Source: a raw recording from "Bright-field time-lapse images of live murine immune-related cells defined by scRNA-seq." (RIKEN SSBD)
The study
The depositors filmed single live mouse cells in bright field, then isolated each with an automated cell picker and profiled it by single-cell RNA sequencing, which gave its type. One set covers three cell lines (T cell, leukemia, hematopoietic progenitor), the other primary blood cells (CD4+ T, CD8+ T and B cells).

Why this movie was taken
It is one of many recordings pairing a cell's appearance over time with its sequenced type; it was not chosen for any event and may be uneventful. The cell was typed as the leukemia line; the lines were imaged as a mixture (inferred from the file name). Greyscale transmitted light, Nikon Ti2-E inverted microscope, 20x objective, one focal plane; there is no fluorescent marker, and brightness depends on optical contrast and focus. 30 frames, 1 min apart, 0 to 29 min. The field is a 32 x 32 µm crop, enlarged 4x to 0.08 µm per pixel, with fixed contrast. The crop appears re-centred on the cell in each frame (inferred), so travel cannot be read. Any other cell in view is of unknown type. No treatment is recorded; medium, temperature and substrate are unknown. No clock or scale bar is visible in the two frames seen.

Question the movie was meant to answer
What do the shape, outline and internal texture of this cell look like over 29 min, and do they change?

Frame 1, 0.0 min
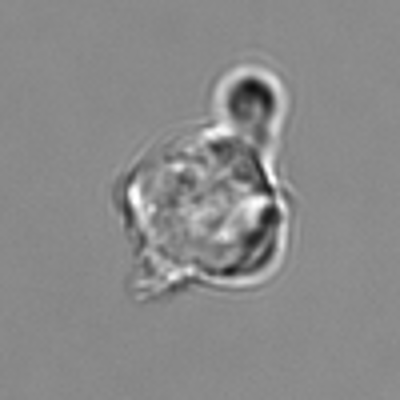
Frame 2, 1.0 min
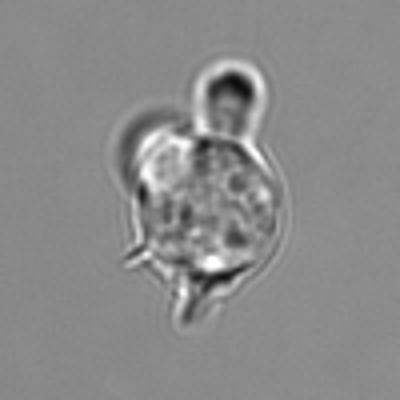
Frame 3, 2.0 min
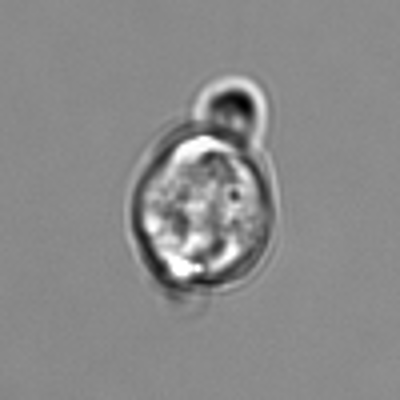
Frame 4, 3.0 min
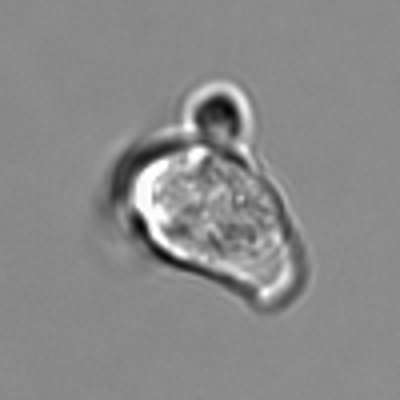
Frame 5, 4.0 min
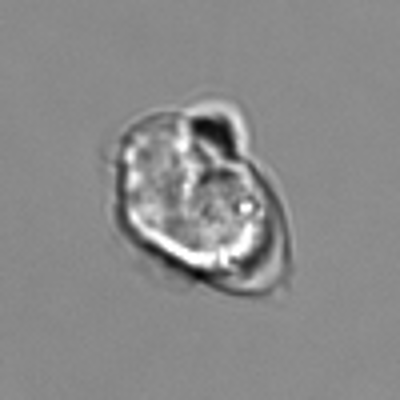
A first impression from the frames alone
The knob keeps its direction and optical contrast while the body reshapes and changes height, as if it were an anchor. Seen: the knob stays on the same side of the cell, within a few tens of degrees, in all 30 frames. It nearly always shows the same dark core and bright halo. The body's rim and interior change contrast strongly around it (heavy rim at 2-5, 8-9 and 27 min, weak rim at 6, 20 and 29 min). Established: uropods and substrate tethers can persist while other protrusions turn over. Inference: the knob may sit at a near-constant height, held by the substrate, while the body pivots, lifts and settles around it. This differs from the notes' choice between a uropod and an attached body, because an anchor would also explain why fraying recurs opposite the knob. Re-centring hides whether the knob is fixed in laboratory coordinates.

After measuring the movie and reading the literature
Cell pivots on its still knob, then leaves
In one of one mouse leukemia cells with a lasting knob, the knob stayed within about half a micrometre of one spot for nine minutes while the body moved around it, then travelled with the cell, usually at its rear; whether it was glued to the dish was not tested.

What is missing comes first: nobody imaged contact between knob and dish, applied flow or marked the membrane, and whether the reference texture lies on the dish or the sensor is undecided. Adhesion is therefore inferred. Everything below is one cell and one release event.

The reader's description mostly holds. The knob keeps to one side in 30 of 30 frames and its contrast varies by about 12%. The body is about twice as variable on three of four measures, but its rim SD is steadier than the knob, and none of these measures height.

The anchor question was thought to need uncropped data. The faint background texture, registered with the cell masked, gives motion relative to that background: 29 of 29 adjacent links agree, 24 of 27 at lag three; a round immobile cell reads as immobile, and one debris spot moves as predicted. Re-centring is thus removed rather than assumed away.

From 1 to 10 min the knob stays within 0.54 um of one point while the body centre moves up to 3.6 um. Only the knob side of the outline is still. Background far from the knob gives the same answer, and so does jittering the hand-placed seeds. The window was picked after seeing the track, and the knob moved 2 um in the first minute.

Between 10 and 12 min the knob leaves, in steps of 5.9 and 9.4 um; the cell is drawn out and blurred material lies toward the old site. It then travels with the body, behind the motion in 17 of 20 larger steps. The best estimate of travel is about 80 um; refits with other masks give 50 and 67, although at least 27 of their 29 adjacent steps agree. Either way a lasting anchor fails the reader's own test. A transient one is compatible.

The simplest biology is a uropod slow to let go. Attached leukocyte rears that stretch and then release are known; the nearest paper opened is on calpain-inhibited T cells (PMC2994845), with neutrophil parallels (PMC3808352, PMC10431918). What remains new is only the timed episode in one cell with no recorded treatment. A passive rear, or a stuck fragment later towed, would look similar. A faint line beyond the knob might be a tether but is near the noise.

No other opened movie repeats it (0 of 5), but only one is an informative negative, because two cells barely moved, one had neighbour artefacts and one could not be registered. The record says nothing about it.

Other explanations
(1) Lasting anchor through the movie: refuted by knob travel, which every adequate variant shows to be tens of um; <0.03. (2) Passive rear, no adhesion: the body bulges about an inert tip before it polarises; against, the body centre swings 3.6 um about a tip still to 0.5 um and the departure is sudden; 0.15. (3) Attached debris, fragment or small dead cell stuck to dish and cell, then towed: same track; smooth necks argue against, but it cannot be excluded; 0.12. (4) Stage drift or flow explains the travel: if the texture belongs to the sensor, stage motion would add. Texture mosaics of 5 movies share no match, which does not decide, since crops need not overlap. Against drift: irregular steps, no correlation with plate13_70 on the same plate (r = 0.10, -0.08; simultaneity not known), 0.9 um net in plate3_24; 0.05. The still phase would survive unless drift mimicked the knob. (5) Registration locking on the knob, or codec pattern: excluded for frames 2-11 by far-from-knob background.

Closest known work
Nearest, PMC2994845 (opened): T cells on ICAM-1 with calpain blocked keep the trailing edge attached, grow thin rear extensions and elongate until tension ruptures the link; controls show a hand-mirror shape with a detached, upward uropod. Same: attached rear, stretch, release. Differs: inhibitor, T cells, LFA-1 label; there the uropod shape is lost when the rear is stuck, here a rounded knob persists through both phases. PMC3808352 (opened): filamin-A-null neutrophils fail to retract the uropod; in MLCK-inhibited neutrophils (cited there) thin rear membrane stays anchored. Differs: perturbed neutrophils. PMC10431918 (opened): neutrophil uropod trapped at the vessel wall, then CD31-aided detachment. Differs: in vivo neutrophils. PMC7010256 (not opened, abstract): human CLL cells spontaneously polarise with a uropod. PMC9786993 (not opened, abstract): retraction fibres behind migrating cells. Left as new: only a timed still-then-release episode of a persisting knob in one cell of a mouse leukemia line with no recorded treatment.

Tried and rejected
Whole-movie refits from sub-regions: diverge by 11.5 um (wider mask), 29 um (knob surroundings excluded) and up to 73 um (small regions); adjacent steps still agree at 22-28 of 29. Sensor-or-dish test by texture mosaics: no match, undecided. Rim SD as focus proxy: CV 0.09, no support. Single-frame thread detection: mostly weak. Halo pole against motion in plate13_70: cos -0.41, 68% of 25 steps, weak. A second pause, frames 17-19: knob and body equally still (0.79 um each), so not evidence of anchoring. plate11_87 hits: neighbour artefact. 'Fraying recurs opposite the knob because it is an anchor' is not specific; a crawling cell with a rear uropod predicts it too. Processing: re-centring alone cannot produce the result, as it is removed by registration; frames are neither averaged nor dropped; single-plane imaging does prevent any reading of height.

